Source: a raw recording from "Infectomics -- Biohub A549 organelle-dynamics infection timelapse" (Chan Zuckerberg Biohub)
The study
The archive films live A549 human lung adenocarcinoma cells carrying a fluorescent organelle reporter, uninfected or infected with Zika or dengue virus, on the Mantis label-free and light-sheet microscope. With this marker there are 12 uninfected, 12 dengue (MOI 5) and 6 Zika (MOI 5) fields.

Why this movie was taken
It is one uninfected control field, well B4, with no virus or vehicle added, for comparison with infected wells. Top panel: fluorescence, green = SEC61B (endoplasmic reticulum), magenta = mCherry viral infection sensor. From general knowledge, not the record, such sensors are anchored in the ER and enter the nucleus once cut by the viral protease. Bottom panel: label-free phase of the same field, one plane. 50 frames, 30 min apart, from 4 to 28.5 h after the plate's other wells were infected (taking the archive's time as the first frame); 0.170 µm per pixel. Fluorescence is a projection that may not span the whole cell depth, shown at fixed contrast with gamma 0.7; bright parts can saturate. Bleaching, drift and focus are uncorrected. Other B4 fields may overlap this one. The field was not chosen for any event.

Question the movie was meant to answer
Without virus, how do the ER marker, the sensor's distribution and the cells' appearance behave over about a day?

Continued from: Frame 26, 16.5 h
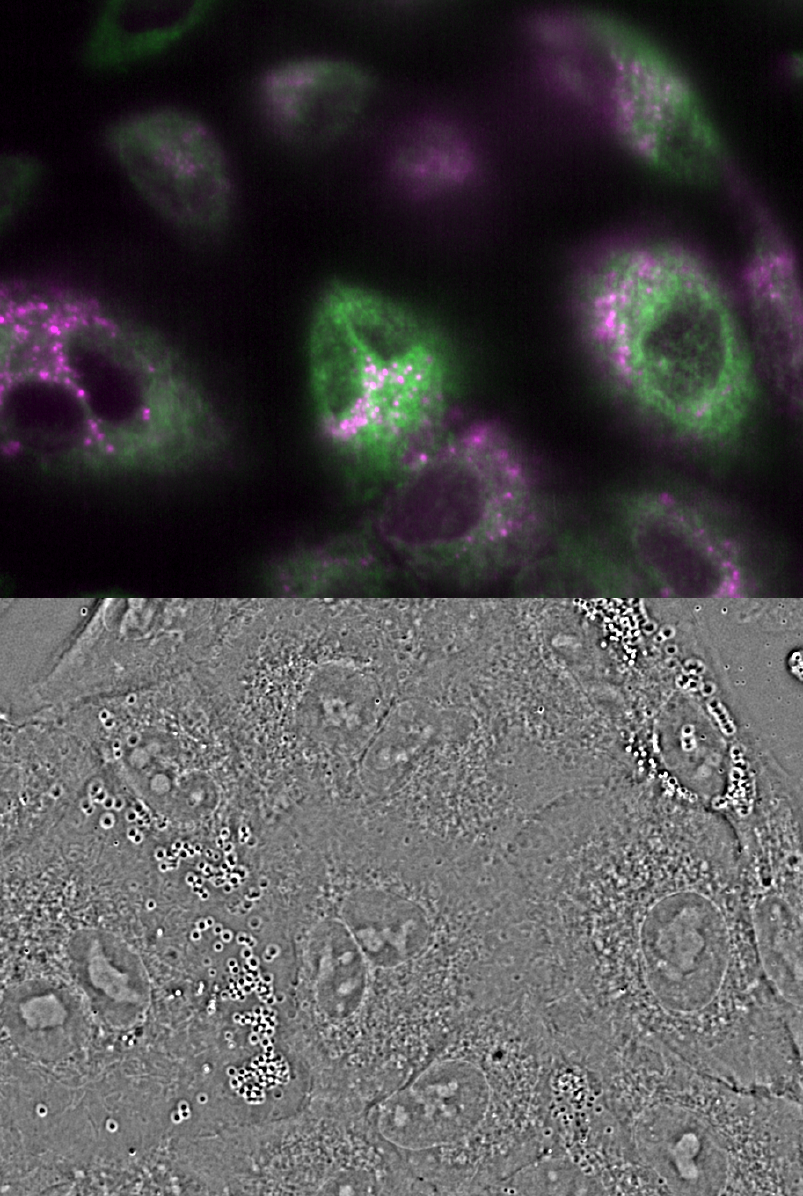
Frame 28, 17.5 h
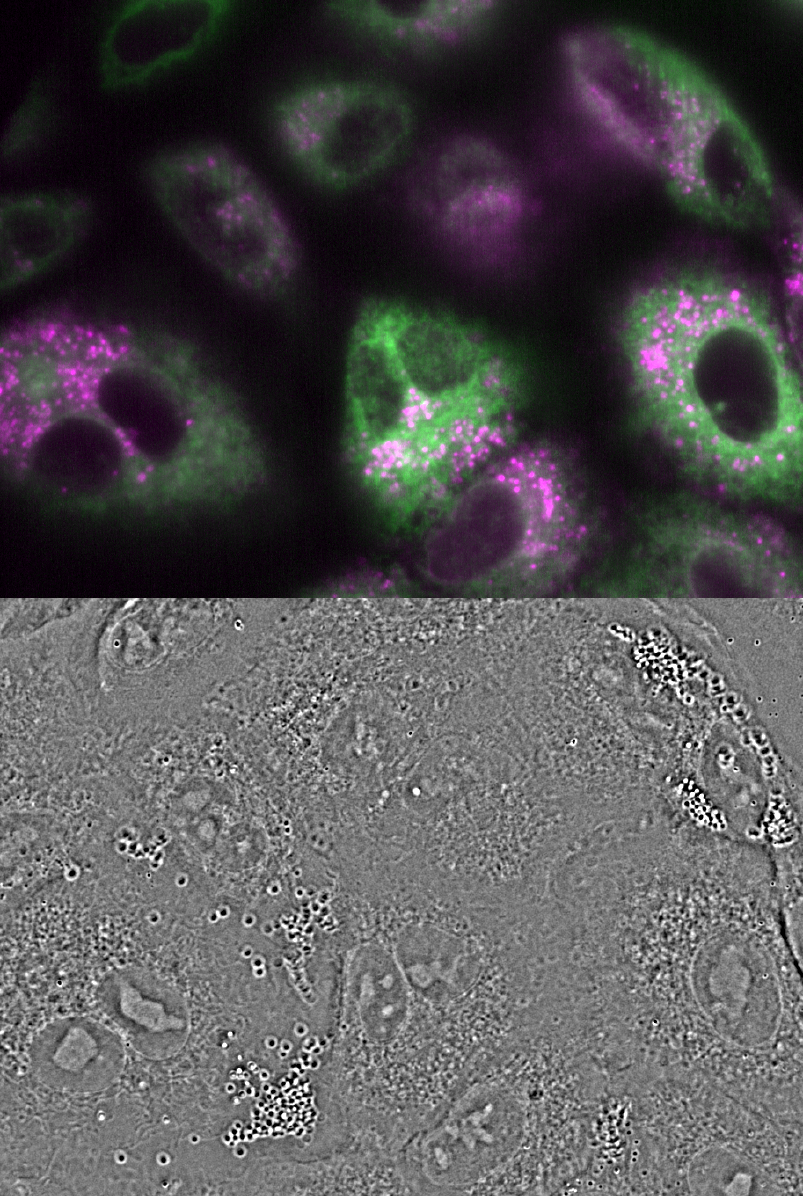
The ER and sensor only partly regain their familiar arrangement by 17.5 h, and this partial return fits focus coming back down rather than ER rebuilding, because phase shows spread cells throughout. Peripheral ER is still missing from most margins, and SEC61B mesh still covers the brightest cell's nuclei. The once-folded nucleus lies partly behind ER mesh at 17.0 h, but by 17.5 h it is dark with a smooth SEC61B rim. SEC61B signal persists at its lower edge at all three times, strengthening the case for a lasting envelope invagination over overlying mesh. That nucleus again tests the sensor well, and it remains cytoplasmic and punctate.

At the sheet's free edge, cells arriving from the far side meet the edge cell: the last oval patch of bare surface beside it at 17.0 h is covered by 17.5 h. Spreading and migration into open space have thus nearly closed this gap, whose edge showed refractile ruffles at 15.0 h.

In the small cell below the brightest one, the nucleus tilts more steeply while its puncta stay on one flank, suggesting that nucleus and vesicle cluster are still being repositioned.

Along the granule-rich border, the column does not complete its merger: by 17.0 h the lower granules pack into an oblique band with few between the groups, then bunch into a compact mass by 17.5 h. Transport and transient contacts still fit this reversible clustering.

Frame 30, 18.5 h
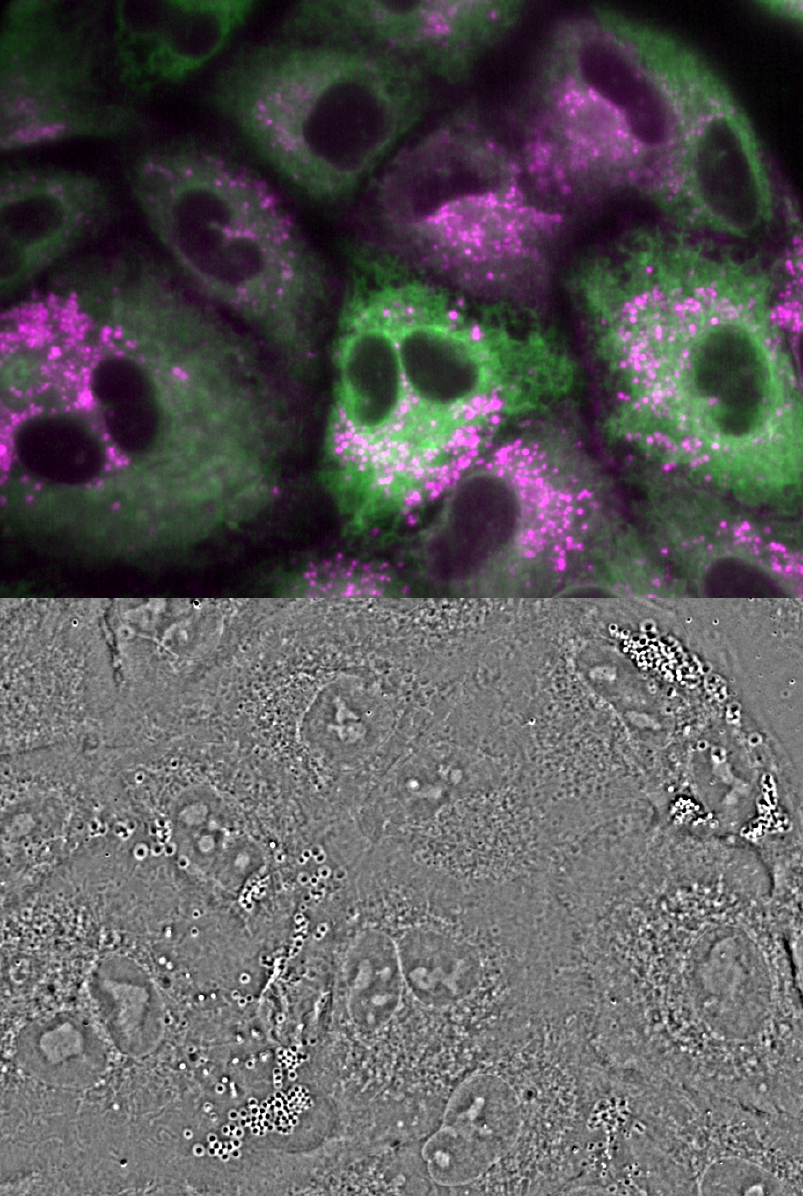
The sheet keeps an extensive peripheral ER. By 18.5 h SEC61B mesh again reaches toward cell borders, and the brightest cell's nuclei are dark and rimmed. Fluorescence probably focused progressively lower, so this is not ER growth.

Nuclear folds persist or recur. The cell above the binucleate one still has the C-shaped nucleus, with a sensor-containing cleft, that it showed in the first hours; it is only blurred at 17.5-18.0 h, so this is a stable shape rather than a new fold. In the small cell below the brightest one, phase outlines a small lower nuclear lobe, echoing the waist seen at 12.5 h and suggesting cytoskeletal constriction rather than division. The once-folded nucleus keeps its lower notch.

The binucleate cell turns its right nucleus upright, its nucleolus changing orientation too. The granules at its border stretch into a column at 18.0 h, then slant into a band. Ruffle-like folds return, first above the C-shaped nucleus, then along the granule border. The sensor still shows no nuclear build-up.

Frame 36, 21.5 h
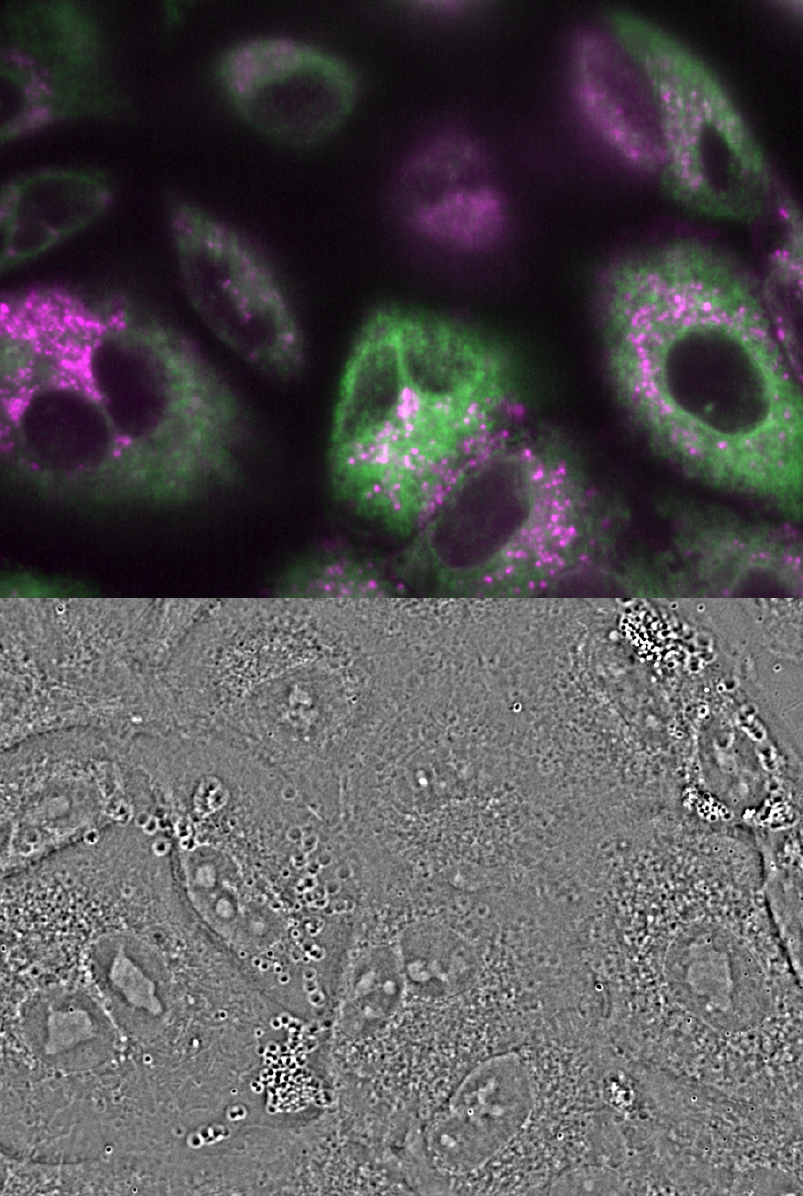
The cells remain spread and attached, with no division seen, while nuclei keep yielding to internal forces. In the small cell below the brightest one, the lower nuclear lobe persists through about 20.0 h, then merges into a nearly smooth oval by 21.5 h. This reversal supports temporary cytoskeletal constriction over division. The once-folded nucleus shows a lower notch at 18.5 h, but a smooth rim enclosing a small SEC61B spot at 21.0-21.5 h, probably a persistent invagination seen at another depth.

In the brightest cell, sensor puncta fill the lower gap between the nuclei by 20.0-21.5 h, suggesting a return toward a site they had mostly left by 12.0 h. Microtubule transport could do this, but a similar cluster was visible there at the high focus of 17.5 h, so the changing focal level accounts for part of it. The granules at the binucleate cell's border loosen and repack into a compact cluster.

SEC61B mesh underlies several nuclei at 19.0 h, whereas peripheral ER fades from 20.0 to 21.5 h, probably as focus rises from basal to upper levels. Phase still shows spread cytoplasm, so this is not ER loss; sensor haze over the uppermost nuclei is likewise not evidence of nuclear entry.

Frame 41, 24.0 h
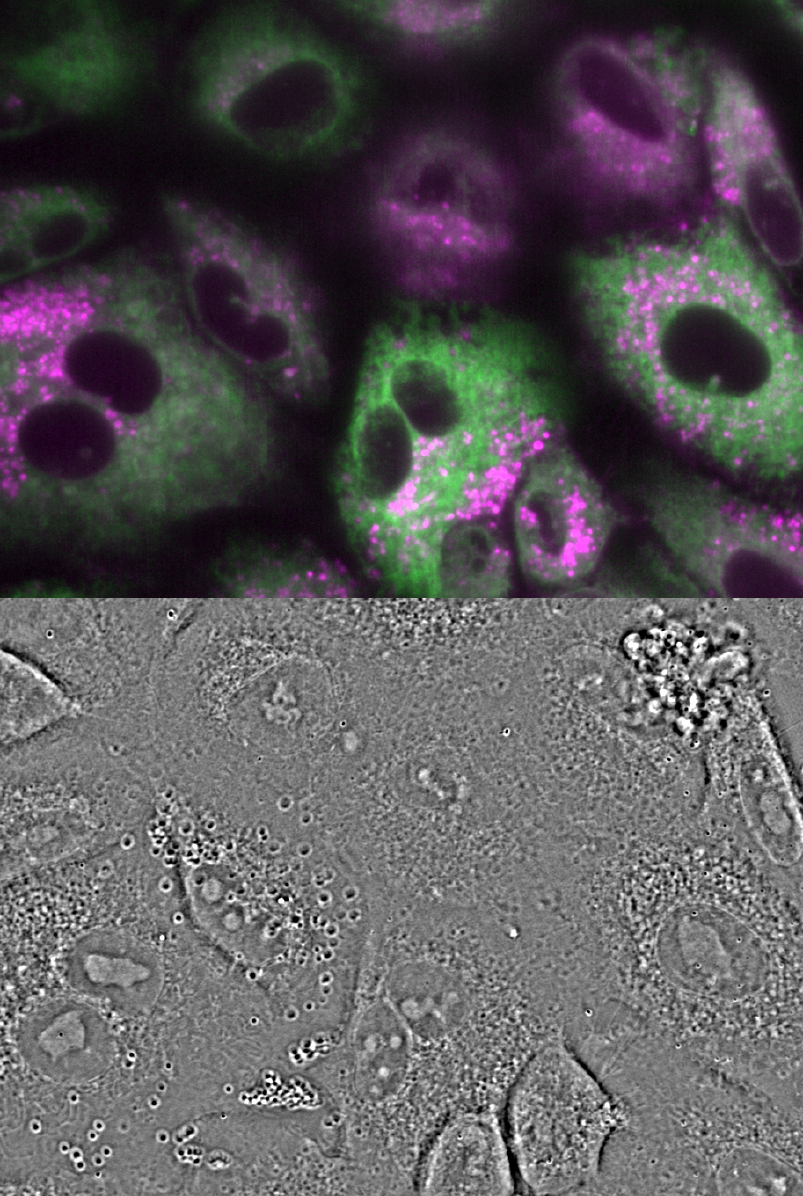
The sheet shows both turnover routes of an uninfected culture here, one division and one probable death. The small cell below the brightest one enters mitosis. Still flat with an intact oval nucleus at 23.0 h, it is rounded by 23.5 h, with SEC61B-bearing membrane around a jagged dark space probably occupied by chromosomes. By 24.0 h a cleft separates two daughters, each with SEC61B and an ER-bordered dark space. Most visible puncta lie in one daughter, suggesting vesicles are partitioned unevenly, although the other is cut off by the field edge.

At the upper right, the granule-laden cell collapses between 23.0 and 23.5 h into a blebbed, refractile mass with vesicle-like SEC61B remnants. Apoptosis is likely, though no death marker confirms it. A puncta-bearing neighbour extends beside the mass by 24.0 h, into ground the dying cell had covered. With no virus, this shows that death belongs to the baseline.

Focus rises until 22.5 h, then falls unevenly to 24.0 h, again giving a clear view of the C-shaped nucleus. Interphase nuclei show no sensor build-up.

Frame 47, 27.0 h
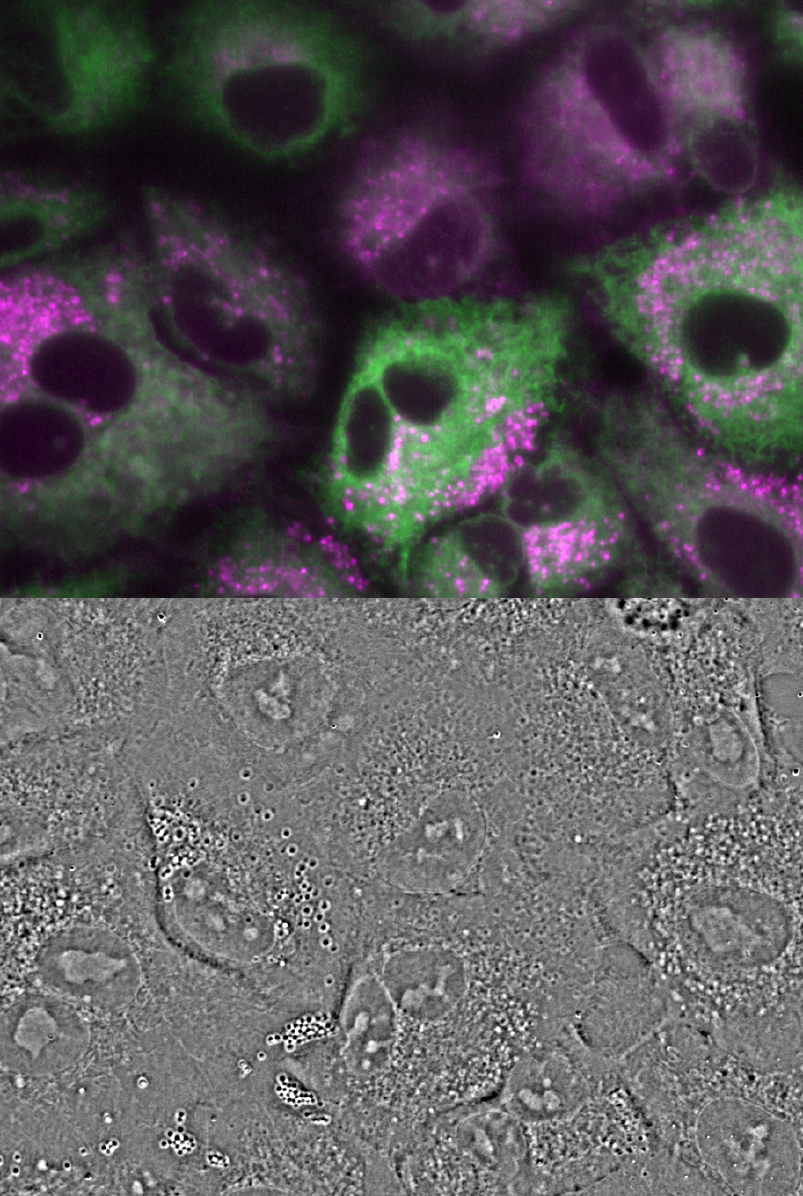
The small cell's two daughters have rejoined the sheet. Both are tall and refractile at 24.0 h but already flat by 24.5 h, so re-adhesion takes no more than about half an hour and probably relies on new focal adhesions and relaxed cortical tension. Their nuclei enlarge within SEC61B rims by 25.0 h. The puncta-rich daughter already shows distinct nucleoli in phase at 24.5-25.0 h, while its sister's small scattered bodies merge into a few by about 26.5 h, consistent with envelope sealing, chromatin decondensation and renewed ribosome production at slightly different rates. Most visible puncta stay clustered in one daughter, roughly three times as many as in the other at 27.0 h, supporting uneven vesicle inheritance, though the other is still partly clipped.

In the sensor-rich cell above the brightest one, puncta swing from below the nucleus to its opposite upper side by 27.0 h while the nucleus shifts downward, again suggesting centrosome-linked repositioning. Its nuclear haze is about a third of the cytoplasmic signal, giving no evidence of sensor entry.

The once-folded nucleus keeps its SEC61B spur at the lower edge, further supporting a stable invagination. The probable corpse slides toward the field edge and stays partly in view, with no visible engulfment, while a puncta-bearing neighbour occupies the ground beneath it. Margins fade at 25.5 h with higher focus, then return.

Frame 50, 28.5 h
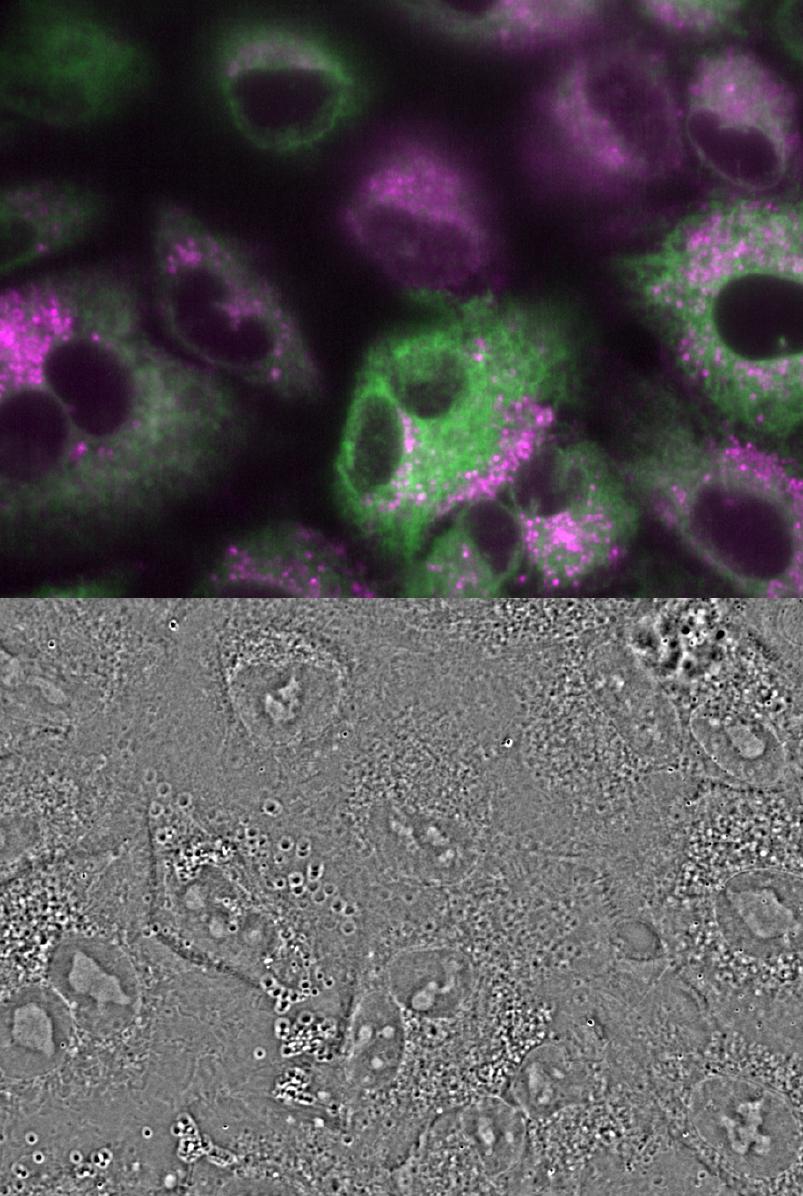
The cells end the day still attached, with sensor signal outside their nuclei, and organelles remain mobile. In the large binucleate cell, the upper nucleus turns upright and its nucleolus turns with it, so cytoskeletal forces probably rotate the whole nucleus. The sensor-rich cell above the brightest one settles its nucleus nearly horizontally beneath a cap of puncta. Near the C-shaped nucleus, refractile granules form a trail along the border toward the lower clusters, consistent with continued transport.

The daughter with most puncta keeps and deepens an ER-bearing fold already present in its nucleus at 27.0 h, so its young envelope is deforming. The once-folded nucleus keeps its SEC61B spot, even appearing detached inside the rim, as an invagination cut at another depth would.

The probable corpse comes further back into view, broader and looser, beside living neighbours, without clear engulfment. Fading margins and ER over one bright-cell nucleus again probably reflect higher focus. Uninfected cells thus combine sensor puncta, changing nuclear shapes, division and occasional death.

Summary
In these uninfected A549 cells, the ER forms a continuous SEC61B-marked network around the nuclei, while the viral sensor sits mainly in perinuclear puncta, probably lysosomes or late endosomes. Cytoskeletal forces probably move both compartments and turn or dent the nuclei. The brightest cell's nuclei go from stacked to nearly side by side between 8 and 10 h. The large binucleate cell turns its nuclei from about 13-14 h onward, and granules along its border cluster and disperse repeatedly. A C-shaped nucleus above it keeps its shape from about 4.5 h to the end.

A cell at the right border rounds at 7.0 h and divides by 7.5 h. A small SEC61B-rich cell turns its puncta at 4-6 h and leaves the field by about 10.5 h. A different cell below the brightest one turns its nucleus and puncta, pinches its nucleus at 12-12.5 h and again at 18.5-20 h, rounds at 23.5 h and divides by 24.0 h; its daughters are flat by 24.5 h. The bare gap at the sheet's free edge closes by about 17.5 h as cells spread into it. A granule-laden cell at the upper right collapses between 23.0 and 23.5 h, probably by apoptosis, and a neighbour moves into its place. Interphase cells otherwise stay spread and attached. The apparent losses of peripheral ER (deepest at 7.0, 16.5-17.0 and 22.5 h) are focus shifts: the main dips occur at the same time points in other wells.

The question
Largely answered for this field, qualitatively. Without virus, the ER remains a perinuclear and peripheral network, clearest at 8.0, 18.5 and 24.0 h, and reorganises during division. The sensor stays cytoplasmic and punctate: sampled nuclei at 8.0, 17.5, 24.0 and 27.0 h show no build-up, with nuclear signal about half the adjacent cytoplasmic signal or less, and about a third in the hazy sensor-rich cell. In a dengue-infected field of the same archive the sensor fills many nuclei by 13.5 h, to roughly the cytoplasmic level, while puncta persist; so nuclear signal, not puncta, separates the two. Phase shows spread, mobile cells with occasional division and one probable death, so puncta, folded nuclei and a dying cell need not mean infection. Changing focus, unequal expression, possible saturation and uncorrected bleaching prevent a reliable measure of ER abundance or sensor level. One field cannot give rates.

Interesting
1. The once-folded nucleus keeps a SEC61B-positive prong or spot near its lower edge from about 13 to 28.5 h, at the notch that was deep at 11 h. It could be a stable envelope invagination left by the fold. I am moderately confident; overlying ER is the alternative. Confocal stacks with lamin and DNA labels would test this, and cytoskeletal inhibitors could show what maintains it.

2. The sensor is mostly in puncta rather than an ER network, and after the 24 h division one daughter holds roughly three times as many visible puncta. Uninfected cells without the sensor show no such puncta, so they come from the sensor. Red fluorescent proteins cleaved from their partners are known to accumulate in lysosomes in worms (PMC10085801), so this could mean lysosomal mCherry and unequal inheritance, leaving less intact sensor to report infection. The puncta are certain, their identity is probable, and the inheritance is tentative because one daughter is clipped. LysoTracker or LAMP1, blots for full-length sensor and tracking of many divisions would test it.

3. Refractile granules repeatedly cluster along the binucleate cell's border, on the side opposite its puncta. They could be lipid droplets held in a separate cytoplasmic domain. But the upper ones overlap the cell with the C-shaped nucleus and the border is too faint to assign the rest, so they may belong to more than one cell. A membrane label would settle ownership; a neutral-lipid dye, a lamellar-body marker such as ABCA3 and nocodazole would test identity and transport.

